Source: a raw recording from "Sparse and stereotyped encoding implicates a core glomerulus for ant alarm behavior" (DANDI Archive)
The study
The authors image odour-evoked calcium responses in the antennal lobe, the brain's first smell centre, of living clonal raider ants (Ooceraea biroi). They ask how alarm pheromones and general odorants are represented across its glomeruli, and how alike this is between individuals.

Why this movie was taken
It is one of many single-odour recordings, here a negative control from the general odorant experiment: paraffin oil alone, given from 2.3 to 7.3 s. The animal is a 60-day-old worker (ObirOrco-QF2, 15xQUAS-GCaMP6s, ie1-DsRed). GCaMP6s in olfactory sensory neuron axons brightens as calcium rises. Right antennal lobe; up is lateral, right anterior, though the picture may be rotated or mirrored. Left panel: fluorescence, dim planes brightened. Right panel: largest dF/F among planes against the first two volumes, black 0% or less to white +150%; falls are not shown, and movement or depth drift can cause speckle, patches or bright edges. Maximum projection of 8 of 33 planes (35-140 µm deep, 15 µm apart), so depth is lost. Sideways shifts were corrected; bleaching was not. 40 volumes at 0.83 per second, 0 to 47.18 s; 0.385 µm per pixel.

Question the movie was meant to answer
Does fluorescence in the antennal lobe change during or after paraffin oil alone, and if so where and when?

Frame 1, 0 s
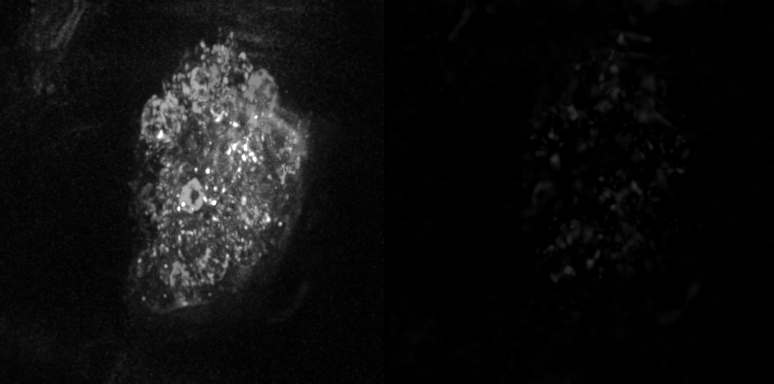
The antennal lobe is resting before any stimulus, with its olfactory sensory axons holding GCaMP6s at baseline brightness. These axons run in from the antenna and sort by receptor, those of neurons sharing a receptor converging on the same glomerulus; from other work, this ant has roughly 500. There they pass signals to projection neurons and local interneurons, which are unlabelled here, as are sensory neurons that do not use Orco. When an odorant opens receptor-Orco channels, spikes reach the axon terminals, calcium enters to drive transmitter release, and GCaMP6s brightens.

Labelled axons fill the lobe and outline rounded glomeruli, clearest along its lateral side. One central glomerulus is a bright ring around a dark core, as expected if sensory terminals occupy its rim. The scattered brilliant points may be dense varicosities or clumped indicator; their steady brightness alone does not mean firing.

The dF/F panel shows only faint speckle, but this volume is part of its own baseline, so that cannot prove the neurons are silent. The coming paraffin oil tests whether solvent and its delivery, without added odorant, excite any glomerulus. A true response should fill a glomerulus-shaped territory and follow the 2.3–7.3 s window.

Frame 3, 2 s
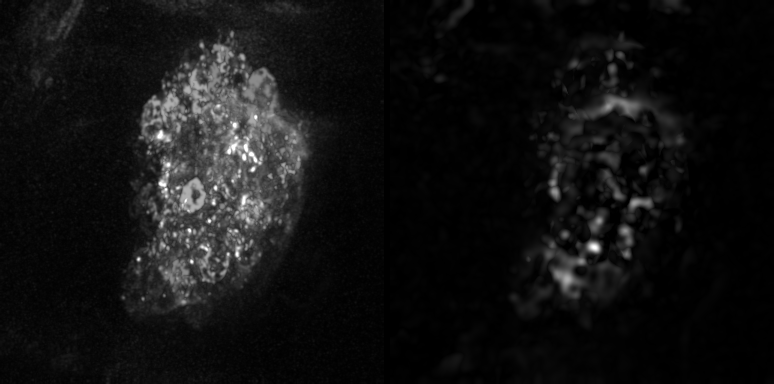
The lobe is already moving before the paraffin oil arrives, and it shifts again as the pulse begins, probably in depth, carrying different slices of its glomeruli into the imaged planes. The sensory axons do not look alike at 0 and 1 s: medial outlines are redrawn between them, about as strongly as between 0 s and this volume, taken at about 2.4 s. The dF/F panel hides that first shift because both volumes form its baseline. Now a rounded posterolateral glomerulus has broken into fragments. Calcium entry brightens terminals where they lie; it does not redraw glomerular outlines.

The dF/F increases mostly fit displacement too: a curved band crosses the lateral lobe, with irregular patches and one intense spot medially, and faint streaks appear outside the lobe. None cleanly fills a glomerulus, and the central ring keeps its form without a matching rise. Body or gut muscle contraction or haemolymph pulsing could move the brain, and since movement came first, the solvent need not have prompted it.

A short chain of axon puncta beside the central ring is also brighter, but its rise began at 1 s, before the pulse. Local spontaneous calcium entry is possible there. A small solvent response could still be hidden, and GCaMP6s has barely had time to report one.

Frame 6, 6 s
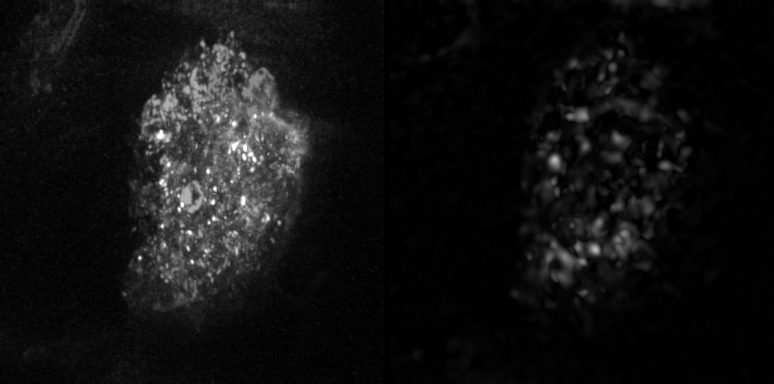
The sensory axons still show no clear odour-like response almost 4 s into the paraffin oil pulse, ample time for GCaMP6s to report a strong one; in this animal's 3-hexanone recording, glomeruli had risen severalfold by now. The lobe meanwhile keeps moving unevenly. At 4 s its lateral glomeruli swing back toward their pre-pulse outlines and the lateral dF/F band starts to weaken, while the medial tissue stays nearer its 2 s position and keeps its patches. By 6 s, scattered small spots have replaced much of that pattern. The medial ring-shaped glomerulus has dissolved into puncta and the central ring has lost part of its outline. Such a lobe-wide change within about a second suggests another brain movement, from muscle or haemolymph pressure, rather than receptors recruiting glomeruli.

The posteromedial patch deserves caution: it stays raised throughout, though its shape keeps changing. Displacement near the lobe's edge is the likelier cause, but weak calcium entry there cannot be excluded. The chain of puncta beside the central ring also stays bright, although it began rising before the pulse. Paraffin oil evaporates poorly, so few molecules probably reach the receptors.

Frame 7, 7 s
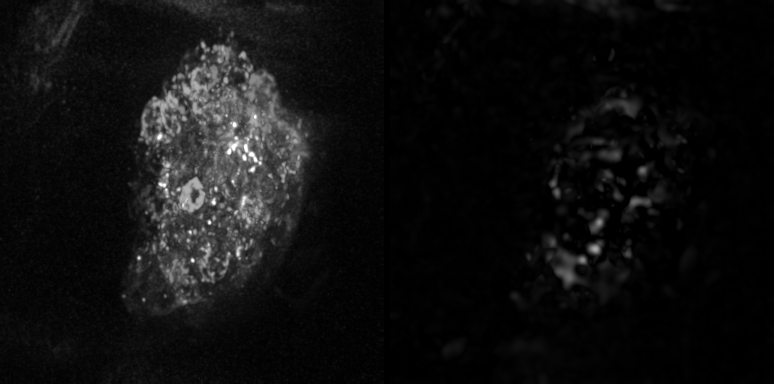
The lobe has swung back toward the position it held at 2-5 s, so the disruption at 6 s was a brief brain movement rather than a wave of sensory firing. The medial ring-shaped glomerulus, reduced to puncta a volume ago, is outlined again, the central ring has regained its full rim, and the lateral glomeruli have firmer borders. Most of the scattered dF/F spots have gone and the curved lateral band has returned. GCaMP6s reports calcium by brightness and usually takes seconds to decay; it could not dissolve and rebuild glomerular outlines in about two seconds. A muscle twitch or haemolymph pulse probably could.

The paraffin oil pulse is ending, and the sensory axons have still shown no clear glomerulus-wide rise. The posteromedial patch remains, now more compact, with a small bright spot beside it. Its persistence through both movements keeps weak calcium entry possible, but the lobe's lasting offset from baseline could also sustain it. Decay now, without another shift in glomerular outlines, would favour calcium.

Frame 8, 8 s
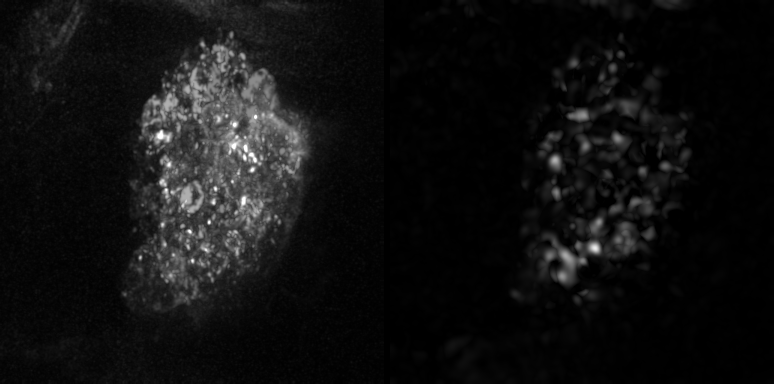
The lobe has probably moved again about a second after the paraffin oil pulse ended, repeating the kind of disruption seen at 6 s. The medial ring-shaped glomerulus has broken back into puncta and the central ring's rim is thinner and fainter, while glomeruli along the anterolateral edge have become more distinct. Some outlines are lost as others appear, which fits axon terminals moving through the imaged planes better than sensory firing. Recurrence points to repeated body or gut contractions, or haemolymph pulsing, though their source is not visible.

Small dF/F spots are scattered across the lobe again. One rounded, mottled medial patch is nearly glomerulus-sized, but a rounded structure has become clearer at the same place, so a glomerulus probably slid into view. A weak response to stimulus offset remains possible. The posteromedial patch is now a hook around a dark core, with the bright spot still beside it. This new movement spoils the hoped-for decay test, leaving calcium there unresolved.

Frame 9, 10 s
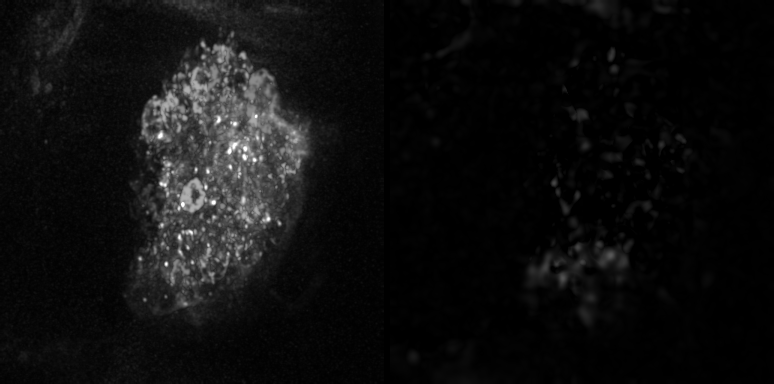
The lobe has probably returned close to its pre-stimulus depth, and most of the apparent calcium signal has gone with the displacement. Within one volume, about 1.2 s, the dF/F spots fade across nearly the whole lobe. The central ring-shaped glomerulus regains its thick rim and the lateral glomeruli their borders. Sensory terminals loaded with calcium should have stayed bright at their original depth, fading over seconds, so little firing seems to have been hidden beneath the movement.

The posteromedial hook and its neighbouring bright spot have collapsed too, as has the mottled medial patch. This weakens the earlier case for calcium entry or an offset response there. A faint, diffuse band remains along the medial end, spilling past the lobe's edge, where puncta look drawn out and no glomerulus is filled. That end probably has not fully settled, though a very weak response remains possible.

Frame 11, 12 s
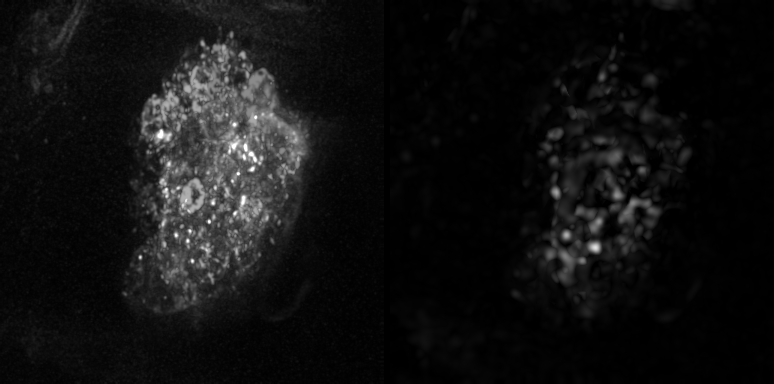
The lobe first settles, then is probably displaced again, well after the paraffin oil pulse. At 11 s its glomerular outlines are intact and the faint medial band has almost vanished within one volume, so that band was probably a leftover of movement. With the tissue near its baseline depth, the sensory axons show only weak speckle about 4 s after the pulse, giving no sign of a lasting calcium response.

By 12 s, dF/F spots again cover the lobe. The medial outlines have broken into puncta and a curved structure outside the lobe has sharpened, which sensory firing would not explain, while the central ring still keeps its thick rim. The strongest spots, posteromedially, are compact rather than glomerulus-shaped. Through the lobe's middle, the axons and their dF/F spots closely repeat the 2-5 s pattern, now without solvent delivery. That weakens the case that those middle and posteromedial gains were a response during the pulse, and favours spontaneous contractions or haemolymph pulsing, though a small late response could be masked.

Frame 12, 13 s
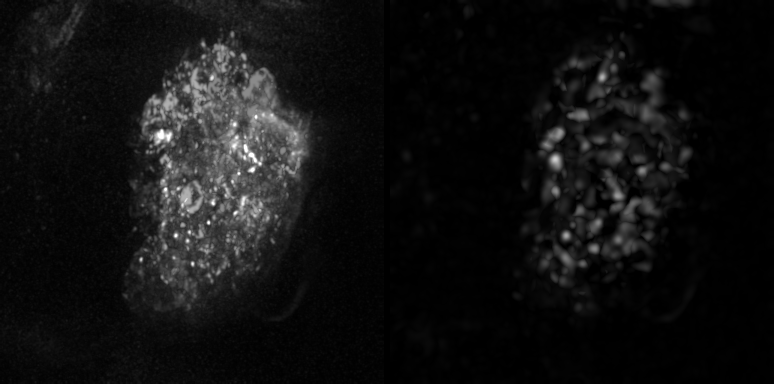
The lobe is probably still moving away from its baseline depth, about 6 s after the paraffin oil pulse, instead of swinging straight back. The central ring's rim, intact a volume ago, has now thinned and the medial axons look more fragmented, while the curved structure outside the lobe remains sharp. The dF/F increases now reach the lateral and posterior parts of the lobe, but the brightest posteromedial spot has faded. A change touching so many unrelated glomeruli at once suits shifting tissue better than firing by neurons that share a receptor.

The strongest increases are now compact spots along the posterior edge, where dense varicosities or clumped indicator entering the imaged planes would give large gains. A broader, weaker patch overlaps an anterolateral glomerulus, the best candidate here for real calcium entry. Yet glomeruli on that edge also became more distinct during the 8 s movement, so displacement is likelier. If the patch outlasts the lobe's return, calcium would become more plausible.

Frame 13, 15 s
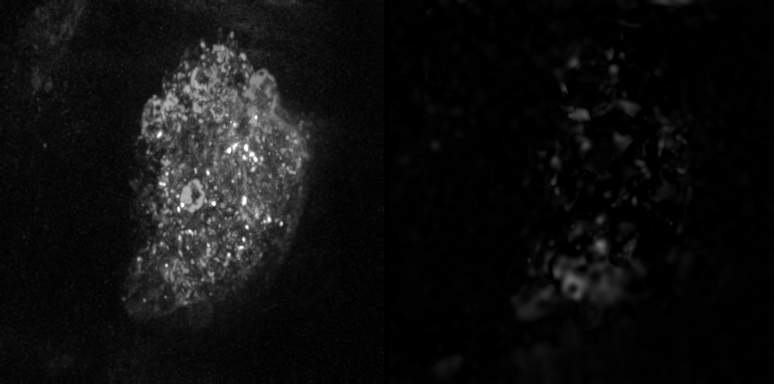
The lobe has largely swung back toward its baseline depth, and most of the apparent signal has collapsed with the displacement. Within about one volume, the central ring-shaped glomerulus regains its thick rim, the curved structure outside the lobe vanishes, and the posterior and lateral dF/F spots mostly fade. The anterolateral patch, the best calcium candidate at 13 s, is gone while its glomerulus remains outlined. That favours displacement, because GCaMP6s in strongly activated terminals should have stayed bright for longer. One small lateral patch persists, but is too compact to suggest a recruited glomerulus.

The medial end now carries a diffuse band with a ring around a dark core, spilling past the lobe's edge, with another faint patch outside it. A similar band followed the return at 10 s and had almost vanished by 11 s, so this end probably settles last or tilts as the brain recoils. Weak medial calcium entry remains possible, but nothing links it to the solvent pulse that ended about 7 s ago.

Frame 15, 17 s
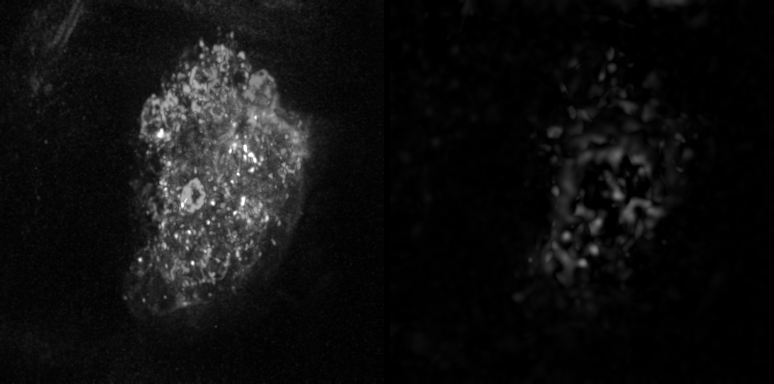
The lobe nearly settles, then is probably displaced again, about 10 s after the paraffin oil pulse. At 16 s the medial ring of dF/F has dissolved and its band has dimmed while the glomeruli keep their outlines, so that signal was probably recoil, as at 10-11 s. The sensory axons again show little near their baseline depth, which argues against a delayed, lasting response to the solvent.

By 17 s, dF/F increases form a broken loop around the lobe's middle, an arch toward its anterior side and compact posteromedial spots. The arch overlaps a mottled cluster of axons that has just become clearer, while thin parallel lines sharpen outside the posterolateral edge, as expected if tissue moved through the imaged planes. The same arch was bright at 2-5 s and again at 12 s, dimming when the lobe returned, so it probably marks axons that one kind of movement brings into view, with or without solvent. The central ring-shaped glomerulus keeps its rim this time, so this shift may be smaller or tilted differently.

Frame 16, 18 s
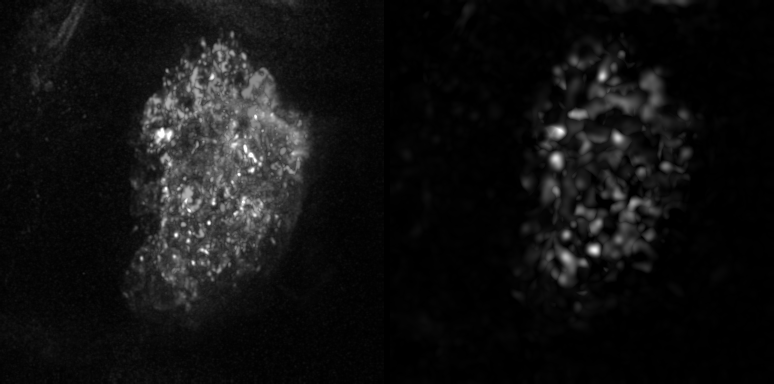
The lobe is probably being carried further from its baseline depth, about 11 s after the paraffin oil pulse, so the limited shift at 17 s now looks like the start of a larger movement. The central ring-shaped glomerulus, still intact a volume ago, has broken up, and lateral glomeruli have lost much of their outline. The dF/F increases have spread across nearly the whole lobe.

The strongest are compact spots along the posterior edge, where a cluster of brilliant axon puncta has enlarged, and posteromedially. The anterolateral patch seen at 13 s, the earlier calcium candidate, has also reappeared. Its return alongside posterior-edge spots suggests that similar movements bring similar tissue into the imaged planes, without any new solvent delivery.

The loop around the lobe's middle has largely fragmented, though the anterior arch persists and is somewhat brighter. Growing with the displacement, it gains no support as calcium entry.

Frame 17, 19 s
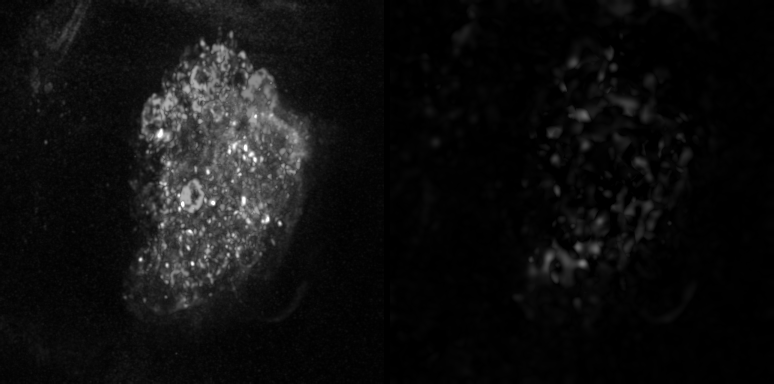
The lobe has swung most of the way back toward its baseline depth, about 12 s after the paraffin oil pulse, and most of the apparent calcium signal has gone with the displacement. Within one volume the central ring-shaped glomerulus regains its thick rim, the lateral glomeruli regain their borders, and the brilliant posterior-edge dF/F spots shrink to faint remnants. The anterolateral patch has nearly faded again although its glomerulus is clearly outlined, as it did on the return at 15 s. GCaMP6s in strongly loaded terminals should have faded more slowly.

The anterior hook is now only a dim fragment, so it gains little support as calcium entry. Posteromedially, a branching band around a dark core remains, resembling the medial signal that followed the return at 15 s. A curved structure outside the anteromedial edge has also sharpened, so that end has probably not settled. Weak calcium entry there cannot be excluded, but recoil explains both.

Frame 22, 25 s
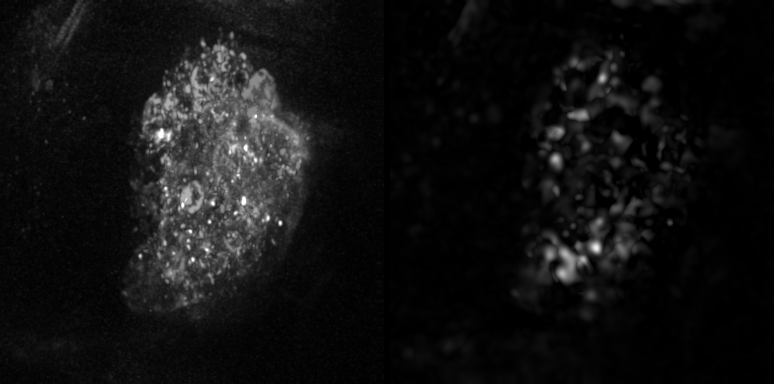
The lobe keeps shifting in smaller steps, then is probably displaced more widely by 25 s, nearly 18 s after the paraffin oil pulse. The central ring-shaped glomerulus keeps its thick rim through 24 s while dF/F patterns change around it, so the medial tissue is probably tilting or stretching more than the lobe's middle. At 23 s a curved band spans the anterolateral axons where one lay at 2-7 s, and it is almost gone a volume later. That is too brief for strong GCaMP6s activation, and its return without solvent weakens any case that the earlier band was a response to the pulse.

By 25 s the ring's rim has thinned and dF/F spots are scattered lobe-wide, as in earlier displacements. The posteromedial signal had nearly faded at 21 s, returned at 22 s and has stayed raised while changing shape, often around a dark core. Repeated movement of one structure through the imaged planes probably explains it. Weak spontaneous calcium entry remains possible, but its timing gives no link to the solvent.

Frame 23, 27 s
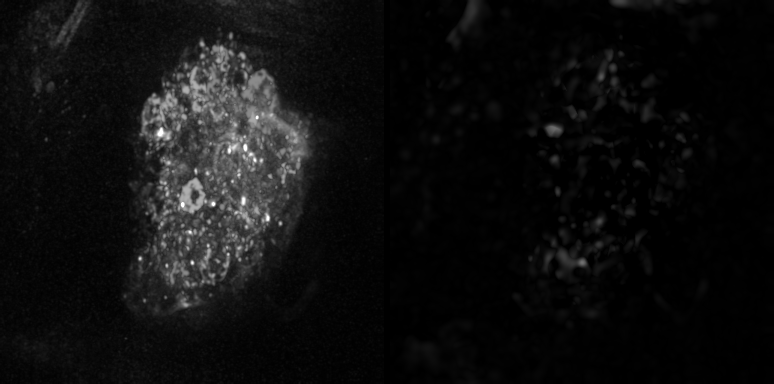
The lobe has probably swung most of the way back toward its baseline depth, nearly 20 s after the paraffin oil pulse, and the lobe-wide dF/F spots have largely faded with the displacement. The central ring-shaped glomerulus regains its thick rim, and rounded outlines re-form among the medial axons. As on the returns at 15 and 19 s, this happens within about one volume, faster than GCaMP6s should fade in strongly activated terminals, so widespread firing at 25 s is unlikely.

One compact spot persists at the posterior edge, over the cluster of brilliant axon puncta. Such a bright cluster gives a large gain from a small residual offset, and the spot fills no glomerulus. The posteromedial signal has dimmed to a branching band, while a faint curved structure has reappeared outside the anteromedial edge, as at 19 s. That end probably has not settled. Weak spontaneous calcium entry there remains possible.

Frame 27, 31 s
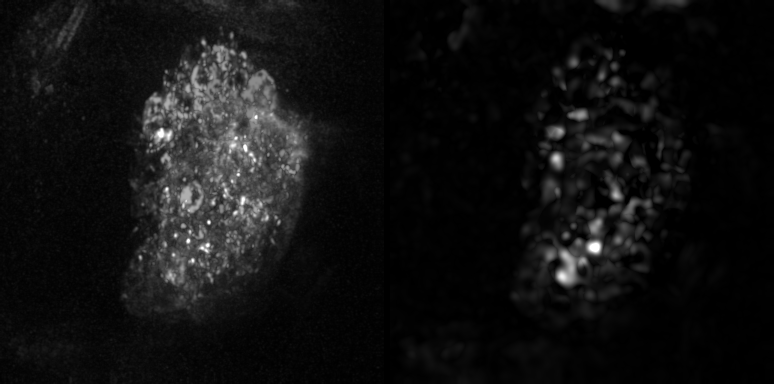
The lobe stays near its baseline depth through 30 s, apart from a shift at its medial end, then is probably displaced widely at 31 s, about 24 s after the paraffin oil pulse. At 28 and 29 s a diffuse dF/F band covers the medial axons and spills past the lobe's edge, much as at 10 s, while the central ring-shaped glomerulus keeps its rim. By 30 s it has shrunk to a branching remnant like that at 27 s, probably too quickly for strongly loaded GCaMP6s terminals, though weak spontaneous calcium entry is possible.

At 31 s the ring's rim fades, the medial outlines break into puncta and dF/F spots spread lobe-wide, strongest along the posterior edge and posteromedially. There, a hook around a dark core lies beside a bright spot, recalling the pattern at 8 s. Its reappearance without new solvent further weakens the case for an offset response then, and suggests that similar movements, probably from muscle or haemolymph, repeatedly bring the same axons into the imaged planes.

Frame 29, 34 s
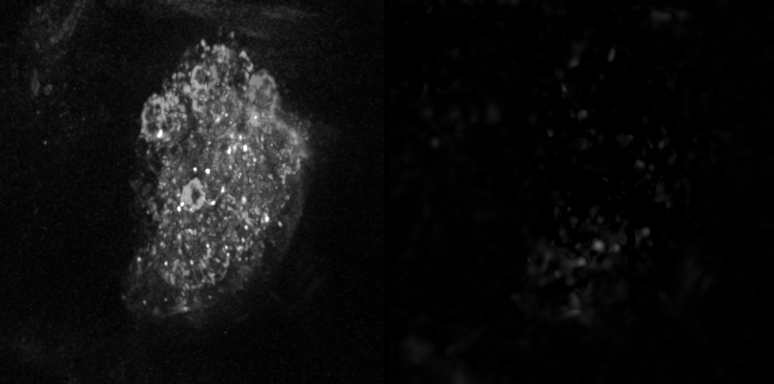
The lobe holds its displaced position for about two volumes, then swings most of the way back toward baseline depth by 34 s, nearly 27 s after the paraffin oil pulse. At 33 s most of the dF/F pattern is retained, including the posteromedial hook and its bright spot, while an arch reappears across the anterolateral axons, the same band seen at 2-7 and 23 s.

One volume later, the arch, the hook and the posterior-edge spots have almost all gone. The central ring-shaped glomerulus regains its thick rim, the medial ring is outlined again and the lateral glomeruli recover their borders. Terminals strongly loaded with calcium should have kept GCaMP6s bright for longer, so the arch and hook are probably structures that displacement carries into the imaged planes.

Faint puncta persist among the medial axons, without filling a glomerulus. That end again probably settles last, although weak spontaneous calcium entry there cannot be excluded. Nothing suggests a delayed response to the solvent.

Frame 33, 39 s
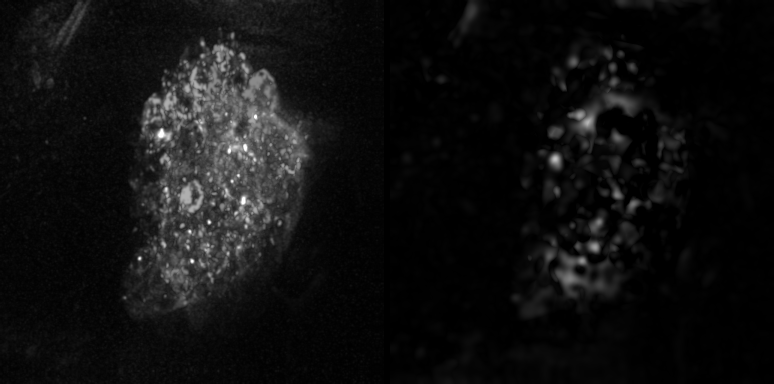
The lobe's medial end keeps shifting while its middle stays nearly still, then the whole lobe is probably displaced at 39 s, nearly 32 s after the paraffin oil pulse. At 35 s a mottled dF/F patch with dark cores covers the medial axons. By 36 and 38 s a branching band has replaced it as a curved structure sharpens outside the anteromedial edge; at 39 s that structure fades and a similar mottled patch returns. The medial signal thus changes with the tissue in view, as expected from two alternating positions more than from repeated firing.

Through 38 s the central ring-shaped glomerulus keeps its thick rim. By 39 s the rim has thinned and the posterolateral glomerulus has fragmented, while posterior spots and the anterolateral arch brighten, as in earlier displacements.

The posterior foot of that arch behaves differently. It brightens modestly from 35 to 38 s, while the lateral lobe is nearly still, then jumps to nearly twice its starting fluorescence at 39 s; it stayed dark when the arch appeared at 23 and 33 s. Local spontaneous calcium entry may therefore be starting there, though slow drift to a new depth could also do it. Nothing ties these changes to the solvent.

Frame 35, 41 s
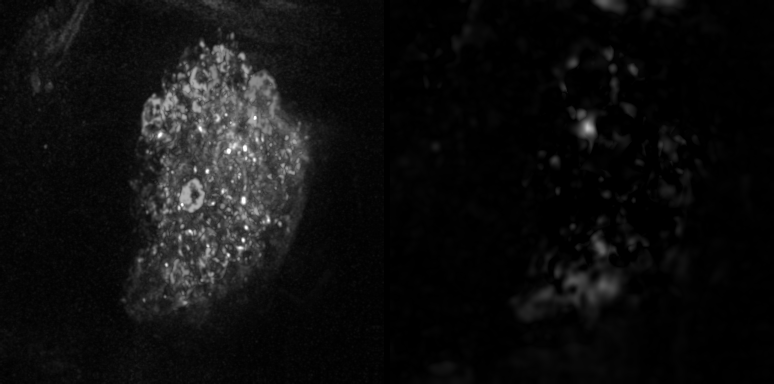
The lobe probably returns toward its baseline depth in two steps, about 34 s after the paraffin oil pulse ended. At 40 s many scattered dF/F spots fade, including the strongest posterior one, while the anterolateral arch persists. By 41 s the arch has largely gone, the central ring-shaped glomerulus regains its thick rim, and the posterolateral glomerulus is outlined again. The brilliant posterior axon cluster shrinks too, so its gain was probably displacement.

The posterior foot of the arch behaves differently: raised since 39 s, it sharpens into a compact spot, about 5 µm across and twice its starting fluorescence, as its surroundings fade. The neighbouring axons now resemble earlier volumes in which the spot was dark, so a simple return to an old position does not explain it. Local spontaneous calcium entry is plausible, although slow drift could have brought a bright varicosity into view. Medially, the mottled patch has given way to a diffuse band spilling past the lobe's edge, as on the return at 10 s, suggesting this end is still settling. Neither signal has a timing link to the solvent.

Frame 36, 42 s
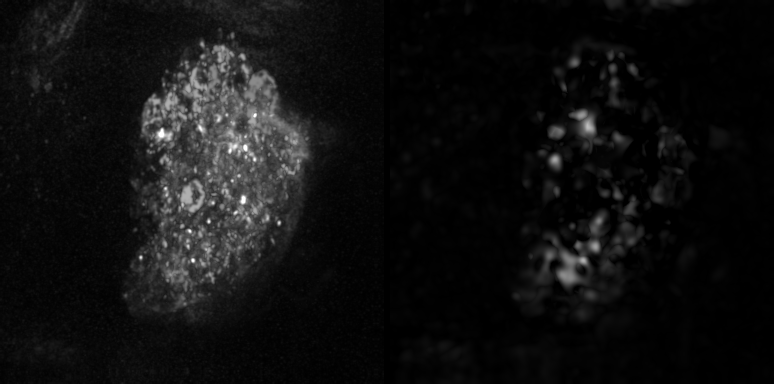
The whole lobe is probably displaced again, about 35 s after the paraffin oil pulse, before its medial end had settled. Within one volume the central ring-shaped glomerulus loses part of its rim, the lateral glomeruli break into puncta, and the brilliant posterior axon cluster enlarges as compact dF/F spots brighten along that edge. Posteromedially, the diffuse band spilling past the lobe's edge gives way to a stronger mottled patch with dark cores, like those at 35 and 39 s. This supports the earlier reading that the medial end alternates between positions, carrying the same axons in and out of the imaged planes, probably through muscle contraction or haemolymph pulsing.

The compact spot at the arch's posterior foot stays bright in place through both the return and this new shift. That modestly strengthens the case for local spontaneous calcium entry, although it fills no glomerulus and residual displacement could still sustain it. Nothing here is timed to the solvent.

